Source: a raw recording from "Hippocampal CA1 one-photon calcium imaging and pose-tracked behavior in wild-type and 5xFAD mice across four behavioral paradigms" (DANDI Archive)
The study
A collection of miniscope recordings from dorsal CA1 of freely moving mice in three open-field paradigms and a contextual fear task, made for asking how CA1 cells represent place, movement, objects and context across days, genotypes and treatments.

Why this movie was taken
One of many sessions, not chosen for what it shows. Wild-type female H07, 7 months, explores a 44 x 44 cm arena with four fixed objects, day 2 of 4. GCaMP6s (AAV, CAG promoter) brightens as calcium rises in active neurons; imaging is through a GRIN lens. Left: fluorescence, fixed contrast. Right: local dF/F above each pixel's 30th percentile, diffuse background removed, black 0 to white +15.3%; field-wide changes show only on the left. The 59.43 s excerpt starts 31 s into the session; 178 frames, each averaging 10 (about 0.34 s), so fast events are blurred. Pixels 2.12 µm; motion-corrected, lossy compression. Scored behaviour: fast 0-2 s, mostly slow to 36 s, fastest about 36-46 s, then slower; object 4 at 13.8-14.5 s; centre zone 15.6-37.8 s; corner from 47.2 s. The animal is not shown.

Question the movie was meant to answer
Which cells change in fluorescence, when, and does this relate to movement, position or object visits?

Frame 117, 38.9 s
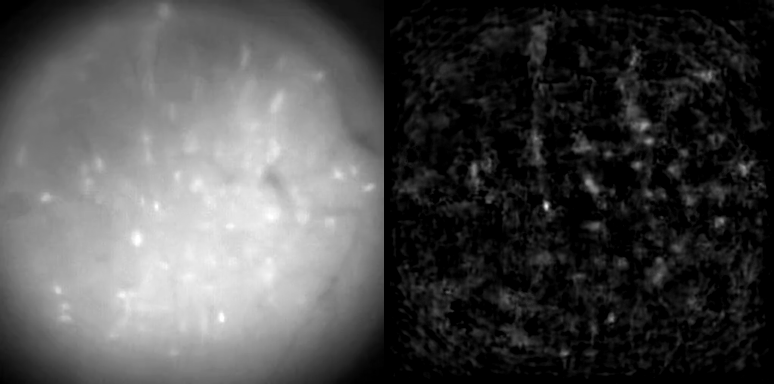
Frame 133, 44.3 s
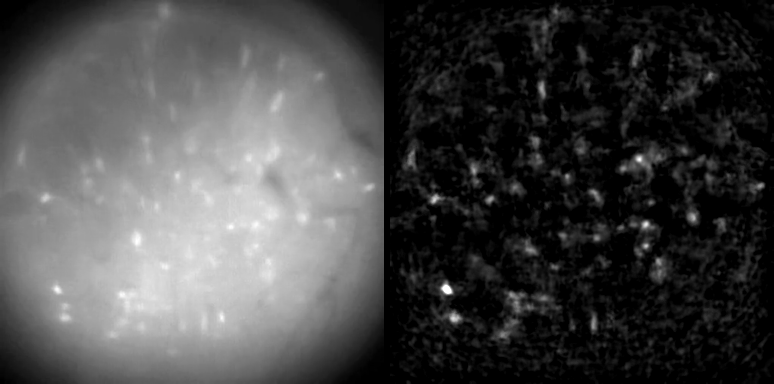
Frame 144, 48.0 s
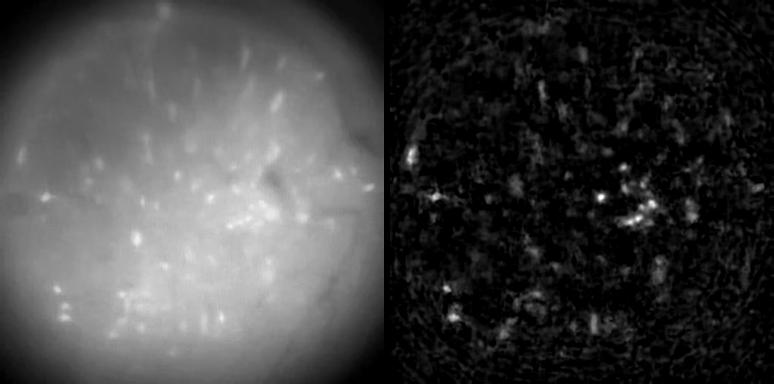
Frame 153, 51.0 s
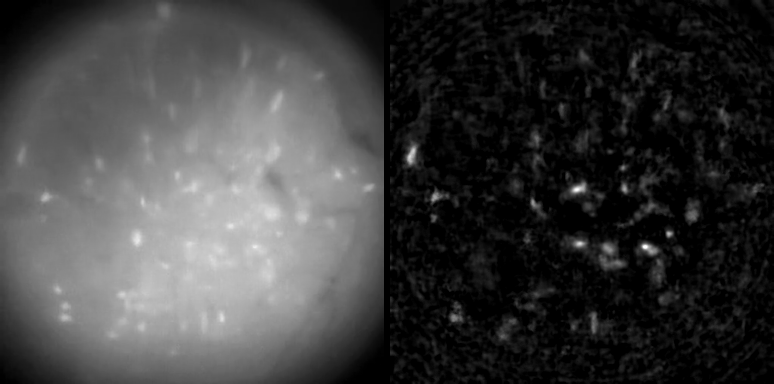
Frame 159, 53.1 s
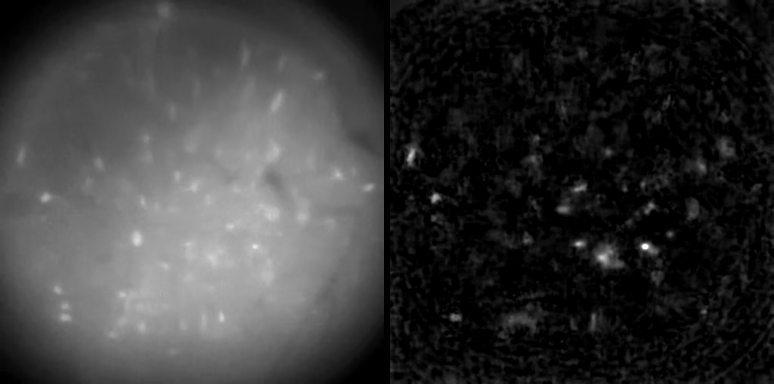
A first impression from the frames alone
A recurring set of soft signals lags the run and outlasts it by many seconds. Seen: soft sites raised at 0-5 s return for the later run, but on a different clock from the diffuse glow. At 37.3-37.6 s the glow is already high and these sites are nearly absent; they become prominent from about 40.6 s, and the right-hand cell and lower-right patch remain visible at 49-53 s, when the mouse is slow in the corner. After the first run the same patch fades over about 5 s. A lag of seconds plus slow offset is longer than expected if these signals simply follow speed through GCaMP6s kinetics. Established: CAG is not neuron-specific, and astrocytes elsewhere show delayed, seconds-long calcium rises after locomotion or arousal. Inference: some may be glia or slowly driven deep cells. Wall or corner position and slow axial drift are the main alternatives.

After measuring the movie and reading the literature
Local spots trail the run-linked brain glow
When the mouse runs, the whole image brightens first and many individual bright spots follow a second or two later and fade more slowly; slow sensor response and continued nerve-cell activity probably explain most of this, but the exact delay depends on how the background is removed.

Two tests the finding needs cannot be run on these clips: a calcium-insensitive reference and histology. A third came out partly against a simple reading: raw fluorescence at the sites shows no lag at all, because diffuse glow dominates every pixel. The lag belongs to the local signal left after the glow is removed.

Within that limit, the observation stands. The pattern of the opening seconds returns in the later run (r 0.74). Of 89 unsaturated sites chosen from the opening alone, 60 follow the glow in the later run, and 44 of those 60 lag it. The right-hand site is below baseline at frames 111-113, highest at 131-140, and still raised at 146-156. Two background methods agree on the direction.

They disagree on the size. Subtraction gives a delay constant of 2.5-3.25 s; dividing by a surrounding ring gives 5.5 s, and allowing leftover glow gives 6.5 s. Isolated transients in the same movie decay in 1.6 s (quartiles 1.0-5.2); published AAV-GCaMP6s half-decay is 1.8 s, about 2.6 s as a time constant. So ordinary sensor kinetics can account for the faster sites. They do not by themselves account for the 20 of 55 needing more than 5 s. Continued firing is the simplest addition (inference). Glia are possible: cortical astrocytes trail locomotion by 2.5 s, but nothing here identifies a cell type, and slow sites are no larger than fast ones.

Could processing make it? Averaging to 0.34 s blurs but is too short to create seconds of lag. Over-subtraction could; a positive or near-zero leftover-glow term argues against it in the main movie, though random sites vary widely. The 59 s excerpt holds one run onset and one run end already under way, so wall, corner and slow drift are confounded here. The image shifts by up to 0.35 px during the run but recovers before the sites fade; axial shift is not excluded.

The direction repeats in five of five other clips, clearly in four. Lagging sites among coupled ones are 17/19, 38/45, 15/21, 7/8 and 5/6, but in H02 and H01 few sites are coupled, near the shifted-glow null of 0-4%.

The record does not mention this. The nearest paper opened is from striatum, where diffuse GCaMP6s signal leads cell bodies by 2 s and decays faster. What is left as new is a CA1, running-related instance, mostly a caution: delay behind speed or background does not identify a cell type.

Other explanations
Astrocytes or other glia as a meaningful contributor (about 15%). For: CAG is not neuron-restricted (established); cortical astrocytes lag locomotion by 2.5 s [1.6-8.3], neurons -0.16 s; 20 of 55 slow sites. Against: no morphology or marker; slow sites are not larger; timing overlaps GCaMP6s neurons.
Background-removal effect as main cause (about 12%). Over-subtracting haze from a haze-like signal would delay what is left. For: no lag in raw traces; tau changes from 2.5 to 6.5 s with method. Against: two different removals both lag; a free haze term is positive or near zero in the main movie (+0.46, +0.02), not the negative value that over-subtraction predicts; random sites have no haze dependence on average, but 5-95% range -5.6 to 7.1 is as wide as the soft-site slope of 7.6.
Focal or lateral shift as main cause (about 8%). For: up to 0.35 px vertical shift in the run; one shadow's contrast lagged. Against: shift back near zero at 48.3 s while sites stay raised; shift/blur/static terms explain 1-9%; 18 dark features show mixed-sign dependence on the site trace. Axial shift is not excluded.
Wall or corner position (about 5%). Confounded with running in this clip; the lag also appears on day 1 with mixed positions.

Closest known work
Nearest: PMC6338468 (opened). Same: GCaMP6s, microendoscope, freely moving mice, diffuse signal leads somata by 2 s and decays faster. Differs: striatal cholinergic interneurons, event-triggered. Left as new: the same order in CA1 in relation to running, in six clips from five mice, without cell identity.
PMC10278990 (opened): astrocytes lag locomotion by seconds; somatosensory cortex, head-fixed, identified cells.
PMC4177405 (opened): AAV-GCaMP6s half-decay 0.51 s in visual cortex, 1.8 s in behaving motor cortex.
PMC10641898 (opened): CA1 one-photon activity rises with running; no haze lag in the passages read.
PMC12219470 (abstract only): dual-channel miniscope with static red reference, the missing control.

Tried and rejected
Shift, blur and static-contrast regression: little explained. Dark-feature contrast as focus or blood-volume probe: one lagged, 18 together are mixed. Soft/sharp split: both lag (median tau 2.0 and 4.0 s), no soft class. First isolated-transient fits: poorly constrained, replaced by a check. Decay fits after run 2: unconstrained (57 +/- 89 s), not used. Synthetic recovery: tau 0, 1, 2 s returned 0, 0.75-1.25, 1.75-2.25 s; mixtures of fast haze and slow signal were not simulated. My first report's "about a quarter above 5 s" and its claim that one 2.5 s filter suffices were too favourable; a check corrects both.

